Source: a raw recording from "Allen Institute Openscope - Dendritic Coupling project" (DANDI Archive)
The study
Awake, head-fixed mice, free to run on a wheel, watch habituated visual sequences and later versions that violate the pattern. Two depths of visual cortex are imaged at once to ask whether coupling between apical dendrites and somata depends on how well input matches prediction.

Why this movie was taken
It is one excerpt of many recordings, not chosen for its content, so it may be uneventful. Male mouse 661749 (Cux2-CreERT2;Camk2a-tTA;Ai93, 101 days), lateromedial visual area. Layer 2/3 pyramidal neurons express GCaMP6f (brighter when calcium rises). Left: nominal 55 µm, aimed at apical dendrites, may include upper somata. Right: nominal 175 µm, aimed at cell bodies. Bright cells can ghost at the same spot in the other panel. Contrast is fixed but differs between panels (gamma 0.7). Authors motion-corrected and denoised; 3 raw frames (9.5 Hz) averaged per frame, about 0.31 s each, 0 to 50.12 s. Scale not recorded. Movies: 'Touch of Evil' reversed then forward 0.8-9.8 s, reversed 10.8-19.8 s; 'worms' reversed then forward 20.8-29.8 s, forward 30.8-39.8 s; 'Touch of Evil' forward 40.8-49.8 s; blank between. Running (2.5 s means): mostly 7.5-30 s, with brief near-stops around 12.5-15 and 20-22.5 s, and again from 42.5 s; otherwise still.

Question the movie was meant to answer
How does activity in each plane vary, if at all, with forward or reversed movies and with running?

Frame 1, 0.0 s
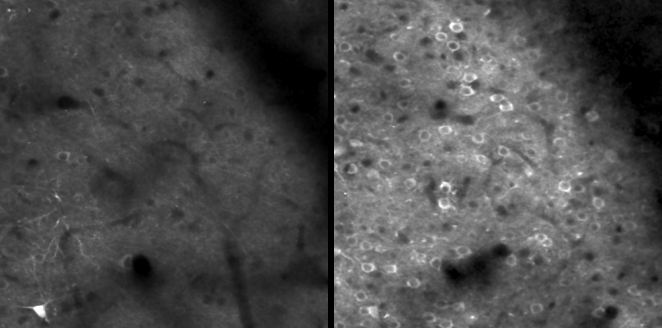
This is a patch of layer 2/3 in the lateromedial visual area of an awake mouse, caught in the blank period before the first movie, with the animal still. Pyramidal neurons receive visual input from other areas largely on their basal and proximal dendrites. Their apical tufts, near the pia, are known from other work to collect much of the feedback from higher areas. Spikes and dendritic events let calcium in, and GCaMP6f brightens within a fraction of a second and fades over roughly a second. The experiment asks whether tufts and somata stay coupled when a learned sequence is violated, while running adds a change in arousal.

In the deeper plane, cell bodies appear as rings because the indicator fills the cytoplasm but stays out of the nucleus. The haze between them is neuropil, and the dark gaps are blood vessels and probably unlabelled cells. The shallow plane is mostly neuropil, with a few somata, a spray of fine branching dendrites and one very bright, filled pyramidal-shaped cell. That cell may be highly active or overexpressing the indicator, and its faint counterpart in the deep plane is probably a ghost. One frame cannot separate resting brightness from activity, so this is only the baseline.

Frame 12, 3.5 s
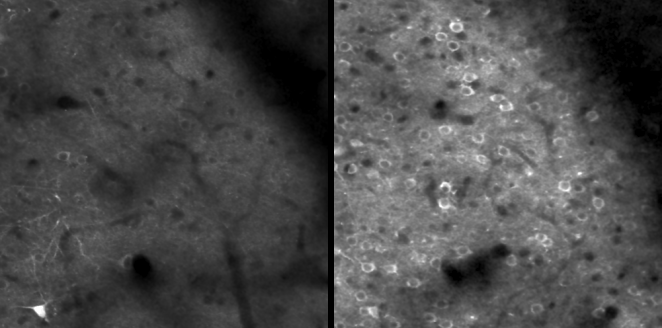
The population shows no clear collective response to the start of the reversed movie at 0.8 s, in either plane, while the mouse stays still. In the deep plane the same ringed somata stay bright and the neuropil between them holds nearly steady. At most, one soma beside the dark vessel region near the top brightens faintly around 2 s and fades again, which would fit an isolated calcium transient but is too weak to be sure of. Layer 2/3 firing is known to be sparse, so a few scattered spikes could easily pass unnoticed here.

GCaMP6f would rise and fall with bursts, so the steady rings probably reflect resting indicator level more than ongoing firing. The same goes for the filled pyramidal-shaped cell and the spray of dendrites in the shallow plane, whose unchanging glow makes heavy indicator expression or persistently raised calcium more likely than discrete events. With no visible change in either plane, this interval cannot test their coupling.

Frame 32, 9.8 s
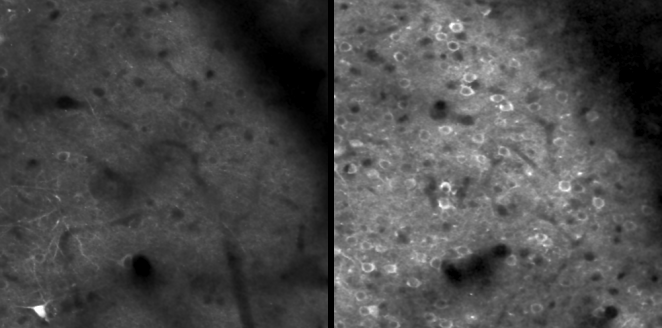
A long dendrite in the shallow plane fires as a whole, while the population still shows no shared response to the clip (reversed, then forward) or to running, which begins around 7.5 s. The thin process beside the spray strengthens slightly from about 4.7 s, then jumps at 6.6 s and peaks at 6.9 s. At its inner end a thicker, irregular structure flares with it, to roughly one and a half times its resting signal. Both are nearly back to rest by about 7.6 s and faint at 9.8 s. Their matched rise and fall suggests calcium entering one neuron, probably a shallow soma or thick apical trunk together with its dendrite, through back-propagating spikes or a dendritic spike. It comes just before running is recorded, so locomotion probably did not trigger it, although arousal can rise ahead of movement. The neighbouring branches stay steady, which argues against a focus shift.

In the deep plane, a small patch near the lower right, probably a soma or clustered processes, flares at 8.8 s and has faded by 9.8 s, and another cell near the left edge follows at about 9.1 s. Both time courses fit short GCaMP6f transients. None of these events has a clear partner in the other plane, but without tracing tufts to their somata this does not show that they are uncoupled.

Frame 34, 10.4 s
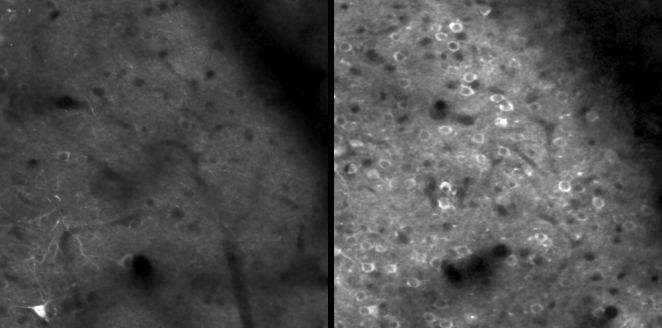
One deep-plane neuron fires, probably in a burst, during the blank just after the first clip (reversed, then forward) ends, while the mouse runs. Just below the paired bright somata, a cell that was only a faint mottled patch at 9.8 s is clearly brighter at 10.1 s and brighter still at 10.4 s. GCaMP6f responds to a single spike within about a tenth of a second, so a climb across two frames suggests several spikes whose calcium signals add up. The cell looks filled rather than ringed, perhaps because the plane cuts it above or below its nucleus. A small spot beside it also brightens and could be one of its processes.

The adjoining somata hold steady and the neuropil changes by only a few per cent, which argues against a brightness or focus shift. The shallow plane shows no matching change. The timing would fit a response to movie offset, but running or spontaneous firing could explain a single event equally well.

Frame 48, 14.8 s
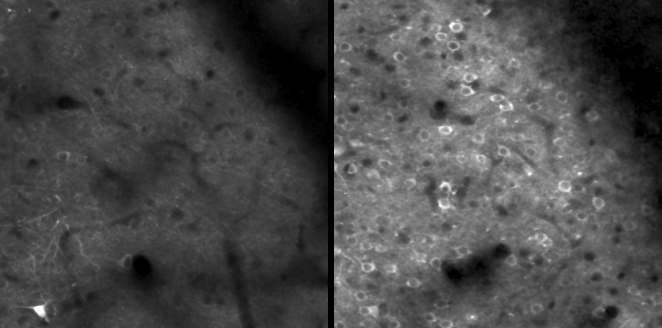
A scattered group of deep-plane neurons fires almost together just after the second reversed movie starts, while the mouse runs, and the activity then thins to single bursts. From 11.0 to 11.7 s, 0.2 to 0.9 s after clip onset, about seven structures brighten, including a cell cut by the upper edge, a soma near the left edge, another near the dim edge and a patch right of the paired somata. Most peak at 11.3 s and are close to rest by 12.0 s. This is more coincidence than independent firing at these rates would usually give, so it could be a visual onset response in a small ensemble. The first clip, begun at rest, drew nothing comparable, so running may have helped, and one occurrence cannot exclude chance.

The cell below the paired somata, active in the blank, joins in and keeps climbing to a peak near 12.3 s. The ringed soma just below the round vessel gap is intense at 14.2 s, near the pause in running, and a ring again by 14.8 s. Its centre probably fills through display saturation and out-of-focus light.

In the shallow plane, a soma near the upper-left vessel brightens from 13.2 s, peaks at 13.6 s and flickers on to 14.5 s, with no deep match, so it is genuine firing. Most other cells stay near rest.

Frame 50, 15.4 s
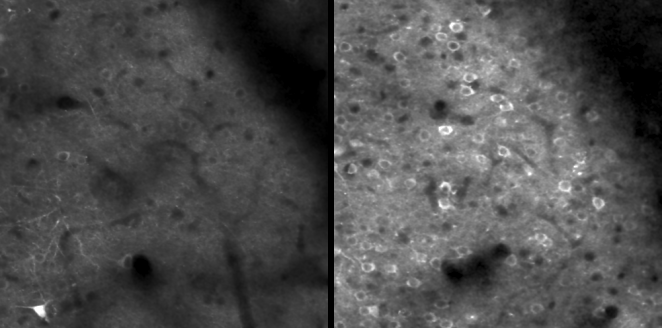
Several structures become active together at about 15.4 s, during the reversed movie and near the return to running. A cluster of small spots just above a bright ringed soma, toward the dim edge of the deep plane, shows one bright point at 14.8 s, slightly more at 15.1 s and several intense points at 15.4 s. The joint rise suggests calcium entering neighbouring pieces of one neuron's processes, probably dendrite or axon crossing the plane, although several neurites could be involved.

In the same frame, the soma below the round vessel gap brightens again after its earlier burst, and two other ringed deep somata, beside the narrow oblique vessel and nearer the dim edge, brighten modestly. Other cells hold steady, so a general brightness shift is unlikely. In the shallow plane, the soma near the upper-left vessel that fired from 13.2 s brightens once more, modestly, at 15.4 s.

This coincidence is smaller than the one just after clip onset and could reflect shared visual or arousal-related input, but it cannot be separated from chance. The shallow soma has no bright deep partner at its position, so its timing shows co-active cells rather than coupling between a soma and its own dendrite.

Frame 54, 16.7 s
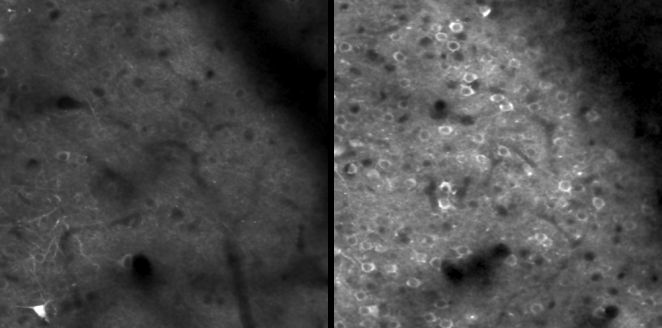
The coincident activity at 15.4 s breaks up, and other deep-plane neurons take over while the reversed movie continues and the mouse runs. The spot cluster loses most of its brightness by 16.1 s and is down to a few faint points by 16.7 s. The soma below the round vessel gap and the two somata that had brightened with it also dim to quieter rings. Decay over about a second fits GCaMP6f unbinding and calcium being cleared after brief firing, and the spots fading together supports a common source.

Meanwhile a diffuse, streaky patch beside a dark gap right of the paired somata rises at 15.8 s, peaks at 16.1 s and is nearly gone by 16.4 s. It is probably local dendrites or an out-of-focus soma. A small ringed soma above the pair follows a similar course, and a cell at the upper edge is brightest at 16.7 s.

This turnover looks more like sparse, changing ensembles than a sustained running effect. The shallow plane's dendrites stay nearly steady.

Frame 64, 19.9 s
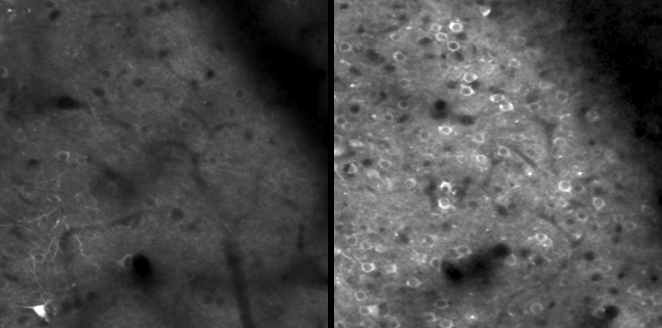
One deep neuron fires repeatedly while small, isolated processes flicker elsewhere, late in the reversed movie with the mouse mostly running. The cell cut by the upper edge climbs from 16.7 s, is strongest at about 17.0 and 18.0 s and stays above rest to nearly 20 s, so several bursts probably overlap. It is the clearest cell-body activity here, and most ringed somata hold steady.

A short bright streak beside a dark gap left of the round vessel lights up at 18.3 s and has largely faded by 18.9 s. A pinpoint nearby fades more slowly, and another, left of the paired somata, stays bright from 18.3 to 19.9 s. By 19.9 s two further spots appear in the same region. These are probably axonal boutons or dendrites cut in cross-section. Calcium clears quickly from such thin compartments, which would suit the streak's brevity, while the lasting point suggests repeated input or firing.

In the shallow plane, two tiny points far from the spray also light up within a frame of the streak, at positions that do not match it, so they are not its ghosts. They could belong to the same axon or fire by chance, and the shallow dendrites themselves stay steady. The last spots coincide with movie offset at 19.8 s, but similar ones came earlier, so an offset response is not needed.

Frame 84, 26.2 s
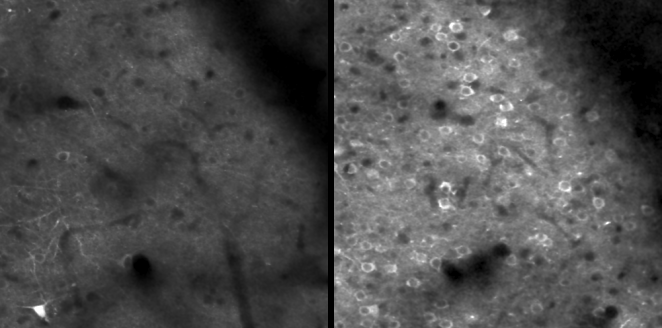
Individual neurons take turns being active as the "worms" clip begins and running resumes after a near-stop, with no shared response at clip onset. In the shallow plane, the soma near the upper-left vessel that fired at 13.2 to 15.4 s fires again, more strongly and with a short process attached. It appears by 22.1 s, peaks at about 22.7 s at more than twice its resting signal and is near rest by 24.3 s. GCaMP6f at this depth therefore also reports cell-body firing, probably several spikes. The deep plane shows at most a trace at that spot, so the shallow cell is not a ghost.

In the deep plane, the patch right of the paired somata fires again at 23.0 s and a different one below it at 24.0 s. A looser group follows between about 24.9 and 25.8 s: the cell at the upper edge, a thin bright streak near the top, a diffuse cell beside it toward the dim edge, and a process in the corner below. A cell below the oblique soma pair flares at 26.2 s. This turnover spans slow and faster running. The group comes about four seconds after clip onset, so it is not an onset response, and sparse firing with occasional shared drive fits better than steady arousal drive.

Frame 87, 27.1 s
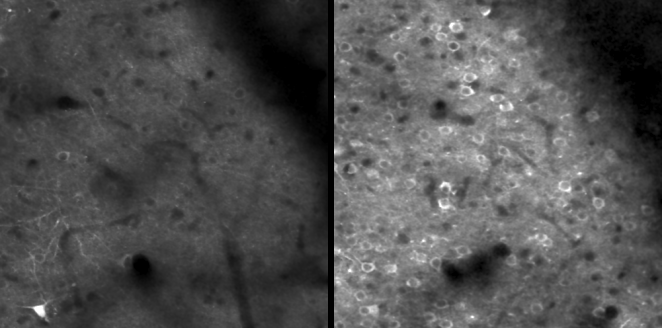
A set of fine processes in the deep plane becomes active together while the mouse runs during the "worms" clip, just as the previously active neuron falls silent. The cell below the oblique soma pair loses nearly all its extra brightness by 26.5 s, suggesting a brief burst that ended quickly. At 26.8 s, several points light up in a loose row left of the large dark vessel, with a few more around a ringed soma farther left. Most persist at 27.1 s.

Their shared onset, within one frame, suggests that spikes are invading beads or boutons along one branching axon, probably a local collateral. Dendrites crossing the plane, or several neurites, remain possible. The nearby ringed somata and neuropil barely change, so a focus shift is unlikely and the parent cell cannot be identified.

The shallow dendrites stay steady, and one event cannot be tied to clip direction or running.

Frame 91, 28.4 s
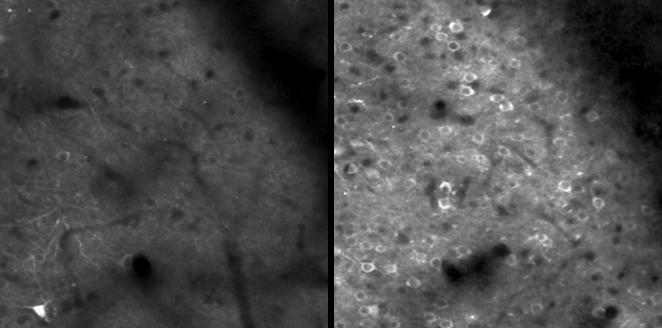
A scattered set of fine processes in the left part of the deep plane fires abruptly at 28.4 s, late in the "worms" clip while the mouse runs, after the previous set has gone quiet. The row of points left of the large dark vessel dims by 27.4 s and is mostly lost by 28.1 s, as expected if calcium clears quickly from thin processes. Then, within one frame, a streak beside a dark gap, a thin beaded line above it, a short process below and several pinpoints brighten together, while nearby somata hold steady.

Their common onset suggests spikes spreading through one branching neurite, probably a beaded axon. The streak and pinpoints match those at 18.3 s, which strengthens the single-source reading, and recurrence in a different movie argues against one specific visual trigger.

Two tiny points also appear in the shallow plane, at non-matching positions, so ghosting is unlikely. They are the same two points that lit up with the deep streak at about 18.6 s, so chance is a weaker explanation now and an arbor reaching both depths is plausible.

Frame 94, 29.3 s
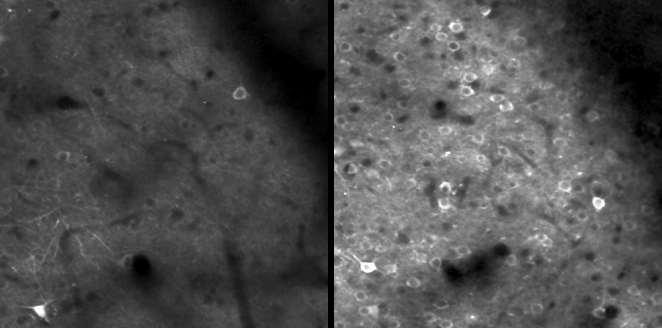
Three neurons fire within about half a second, late in the "worms" clip while the mouse runs. In the deep plane, a ringed soma near the dim edge begins to brighten at 28.7 s, is intense at 29.0 s and is already falling at 29.3 s, suggesting a strong spike burst. In the shallow plane, a ringed soma near the large dark vessel emerges at 29.0 s and is brighter still at 29.3 s, with no deep match, so it is genuine firing.

At 29.3 s, the deep soma left of the large vessel flares along with the process attached to it. Their joint rise is the clearest soma-dendrite coupling so far, probably back-propagating spikes opening calcium channels in the proximal dendrite. It says nothing about the distal tuft. In the same frame one thin shallow branch at the edge of the spray also begins to brighten, while the other branches stay steady. Its timing invites a link to that soma, but nothing here traces the two together.

The streak seen at 28.4 s has largely faded by 29.0 s, while a tight pair of spots above the paired somata lights up, probably boutons. The staggered somatic onsets and quiet neighbours fit sparse firing rather than a shared running response.

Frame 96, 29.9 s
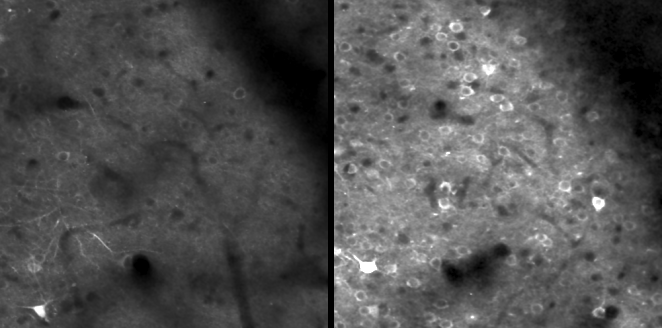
One dendritic branch now becomes active in the shallow plane while the deep soma left of the large vessel keeps firing, as the "worms" clip ends and the mouse runs. The soma climbs from an intense ring at 29.3 s to a saturated, filled cell by 29.6 s, so spikes are probably still adding calcium. Over the same frames, one branch of the previously steady spray brightens along its length and its neighbours change little. It has no deep counterpart, so it is not a ghost. It could be a local dendritic event or back-propagating spikes reaching one branch, but its link to that soma is untraced. The ring emerging in the shallow plane directly above the soma is probably its ghost.

A deep pyramidal-shaped cell near the top flares from 29.6 s, just before clip offset, while the shallow soma near the large vessel fades. The soma near the dim edge remains intense, so its burst was less brief than I suggested.

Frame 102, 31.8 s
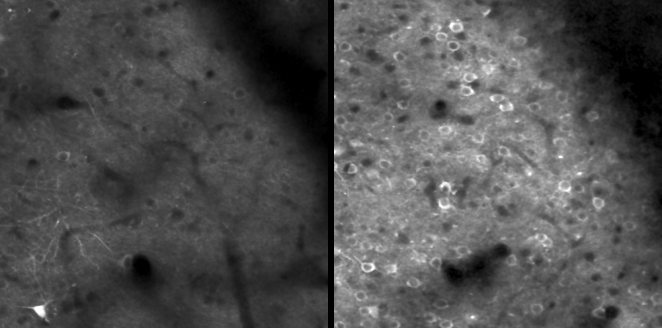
The neurons that fired around clip offset fall silent over the blank and the first second of the forward "worms" clip, as the mouse stops running, though a few others fire first. In the deep plane, the soma left of the large vessel stays saturated until 30.3 s, then returns to a ring by about 31.2 s. Its process is already much dimmer at 30.6 s, probably because thin dendrites clear calcium faster, though saturation hides when the soma began to fall. The pyramidal-shaped cell near the top dims sharply between 30.3 and 30.6 s, and the soma near the dim edge is a ring again by 30.3 s. Meanwhile a soma in the lower corner, a cell toward the dim edge and a diffuse patch beside a bright ring peak at 30.6 to 30.9 s and fade within a second. All three start during the blank, so the new clip did not trigger them.

The shallow branch fades more gradually, close to its neighbours by 31.8 s. This overlap with the deep soma permits a shared source but does not prove one. The ring above that soma fades with it, supporting the ghost reading.

The diffuse glow of both planes also crests near 30.6 s, by about 5 per cent, and then sinks. It could be summed neuropil activity, but its match across planes means it cannot be assigned to one. No new shared response follows clip onset at 30.8 s.

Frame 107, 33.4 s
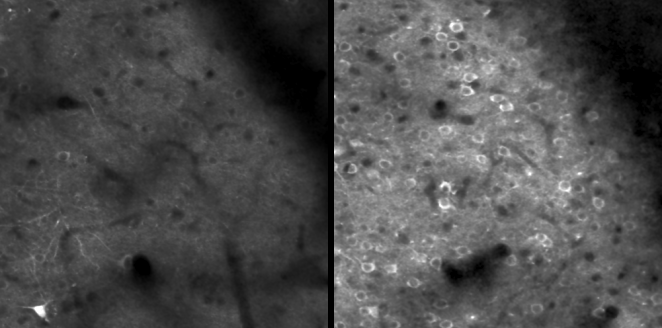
The deep-plane population stays quiet as the forward "worms" clip continues and the mouse stands still, with no soma showing a clear new burst. The soma left of the large dark vessel and its process dim a little further from 31.8 to 33.4 s, the slow tail of calcium clearance and GCaMP6f unbinding after the earlier prolonged firing. The shallow branch has also settled back among its neighbours, so both have returned toward baseline, which still does not link them.

The only new events are small. At 32.8 s a bright spot appears beside the round vessel near the lower edge and is gone by the next frame, and a few pinpoints left of the large vessel brighten briefly. These are probably boutons or thin dendrites.

The lull coincides with stillness and would fit lower arousal, but the mouse was also still during earlier quiet periods with other movies, and activity is sparse even in running, so one lull cannot separate running from clip content.

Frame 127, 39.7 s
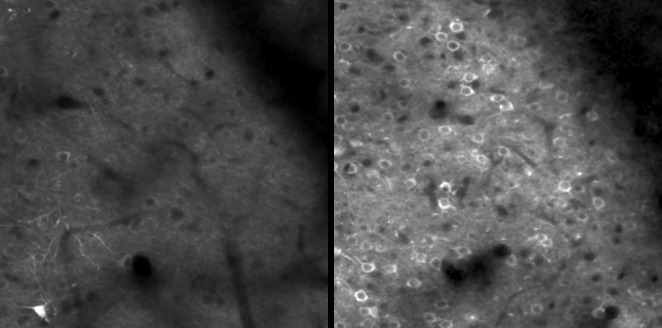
Layer 2/3 firing resumes in both planes while the mouse stands still and the forward "worms" clip continues, so the lull at 33.4 s was not simply a product of stillness. In the deep plane, a cell near the top, beside the brightest ring there, is intense at 34.4 s and near rest by 35.0 s. A soma near the left edge follows at 35.0 s, another toward the dim edge at 35.3 s, and a small wedge-shaped structure right of the paired somata, probably a dendrite or the edge of a soma, at 35.6 s. At 38.5 to 38.8 s a cell at the left edge saturates with its own process, while pinpoints nearby, probably boutons, light up. A soma beside the dark round vessel near the lower edge peaks at the same time, and a ringed soma lower on the left at 39.7 s. The edge cell's process runs alongside the one joined to the soma left of the large vessel but is separate from it, and that soma stays quiet.

The shallow plane joins in. A small patch beside one of the spray's dendrites flares at 38.8 to 39.1 s, and the thin branch that was active near 30 s brightens again from 39.4 s. That soma has not fired, so this branch can be active without it, which weakens their suspected link and favours local dendritic input or another parent cell. These short, separate transients fit sparse firing without a running requirement.

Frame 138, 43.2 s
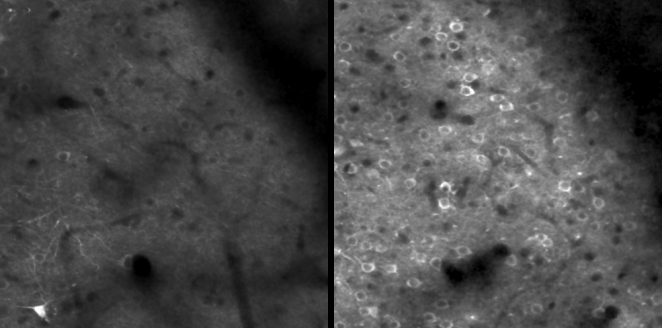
Individual deep-plane neurons keep firing brief bursts through the blank, and a few fire together as the forward "Touch of Evil" clip starts, with no population-wide response to its onset or to renewed running. The soma left of the large vessel flares at 40.0 s, before clip onset, is near rest by 41.0 s, then flares again, just as strongly, at 41.9 s and is back down by 42.6 s. Its own process brightens only slightly with each burst, as expected if these short bursts carry fewer spikes than its prolonged firing near 30 s.

At 40.7 to 41.0 s, around clip onset, at least four cells brighten: one in the lower left corner, a ringed soma near the left edge, a small cell near the top and the pyramidal-shaped cell that also fired at 30 s, which is strongest at 41.3 s. An onset response is possible for this handful, but most cells do not follow.

In the shallow plane, the thin branch lit at 39.4 s is held until about 40.3 s. It rose roughly half a second before the deep soma fired and hardly responds to that soma's second burst, so the two are not tightly coupled. The other shallow dendrites stay nearly steady, apart from a thin neighbour that brightens briefly at 40.3 s. After running resumes, the lower soma of the pair above the round vessel is brighter at 42.9 to 43.2 s, a single-cell change rather than general arousal gain.

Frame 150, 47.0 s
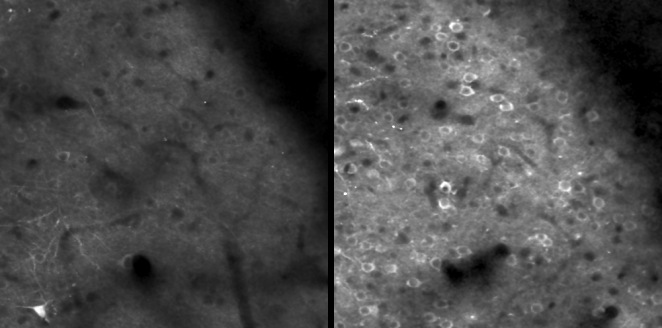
A branching neurite in the left part of the deep plane fires again, abruptly, during the forward "Touch of Evil" clip while the mouse runs. At 46.3 s it is almost invisible. By 47.0 s two beaded strands, a short process below and several pinpoints are bright together, while the somata and neuropil around them hold steady.

The layout repeats the sets at 18.3 and 28.4 s, which strengthens the idea of one beaded axon whose boutons fill with calcium as spikes invade its branches. The parent soma may lie outside the view, since many Cux2 neurons carry the indicator. The same two tiny shallow points brighten with it for the third time, so the arbor probably spans both depths. That would be axonal coincidence, not soma-dendrite coupling. All three episodes fall within running periods but across different clips, so a link to arousal is possible, though three events cannot establish it.

Before this, activity was sparse and scattered. The cell at the left edge and its process fire at 44.4 to 44.8 s, and a soma near the dim edge is bright from about 45.1 to 45.7 s. In the shallow plane, the small patch in the spray brightens at 44.1 s and the thin branch modestly at 45.1 to 45.4 s. The lower soma of the pair above the round vessel dims despite continued running.

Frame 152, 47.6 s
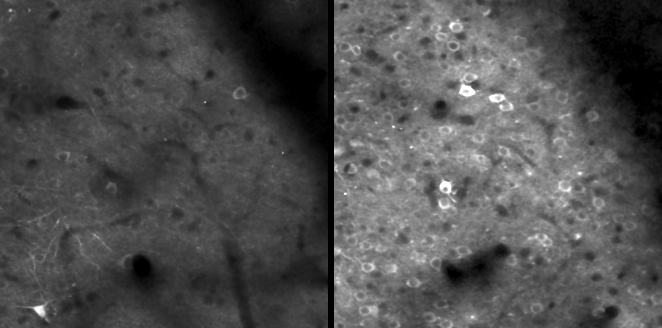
Three deep-plane neurons, one shallow neuron and a shallow branch fire in quick succession late in the forward "Touch of Evil" clip while the mouse runs. The upper cell of the oblique pair jumps in brightness by 47.3 s. The lower soma above the round vessel and the upper of the paired somata are intense by 47.6 s, while their immediate neighbours stay near baseline. With the axonal set just before, this is one of the densest groups of the recording, so shared visual or arousal-related input is plausible, but clip and running were already under way and neither onset explains it.

Beside that paired soma, a thin process emerges with its rise, probably a proximal dendrite filling with calcium as spikes back-propagate. A ring at the same spot in the shallow plane is probably its ghost. The shallow soma near the dim edge, the same cell that fired at 29.0 to 29.3 s, rises from 47.3 s without a deep match, so it appears to be genuine firing. The thin branch in the spray also brightens at 47.6 s. The deep soma left of the large vessel is quiet, so that soma is not driving it.

The beaded strands fade within 0.6 s, while the shallow points peak at 47.3 to 47.6 s and fade more slowly. They trailed the deep set by about a frame at 18.3 s too, so the lag does not argue against one arbor.

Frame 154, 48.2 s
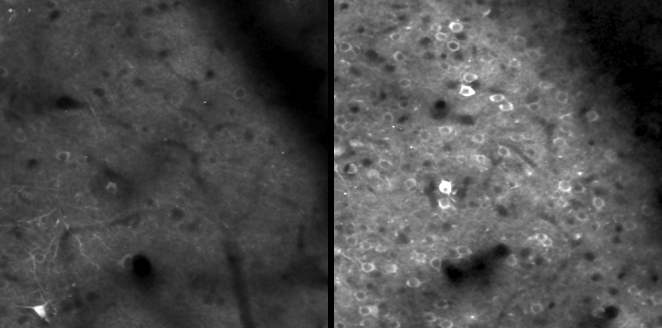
The near-coincident bursts peak and subside one neuron at a time, although the forward "Touch of Evil" clip and the running continue. The upper of the paired somata goes from a bright ring to a filled, saturated cell at 47.9 s, then its nuclear hollow starts to reappear by 48.2 s. Its thin process brightens and dims in step, which supports spikes carrying calcium into a proximal dendrite, though an axon is possible. With the soma-process pair at 29.3 s, this is evidence for coupling near the soma, but it does not reach the tuft.

The upper cell of the oblique pair is already declining at 47.9 s, whereas the lower soma above the round vessel stays intense until then and only eases by 48.2 s. These different courses suggest bursts of different length rather than one shared pulse of drive.

In the shallow plane, the soma near the dim edge fades almost to background by 48.2 s, a short transient. The ring above the paired soma peaks and dims with it, supporting the ghost reading. The thin branch in the spray stays bright at 47.9 s and has mostly faded by 48.2 s, so a dendrite takes part briefly in this episode. It overlaps several deep bursts, so its timing alone cannot name its parent cell, and the other branches change little.

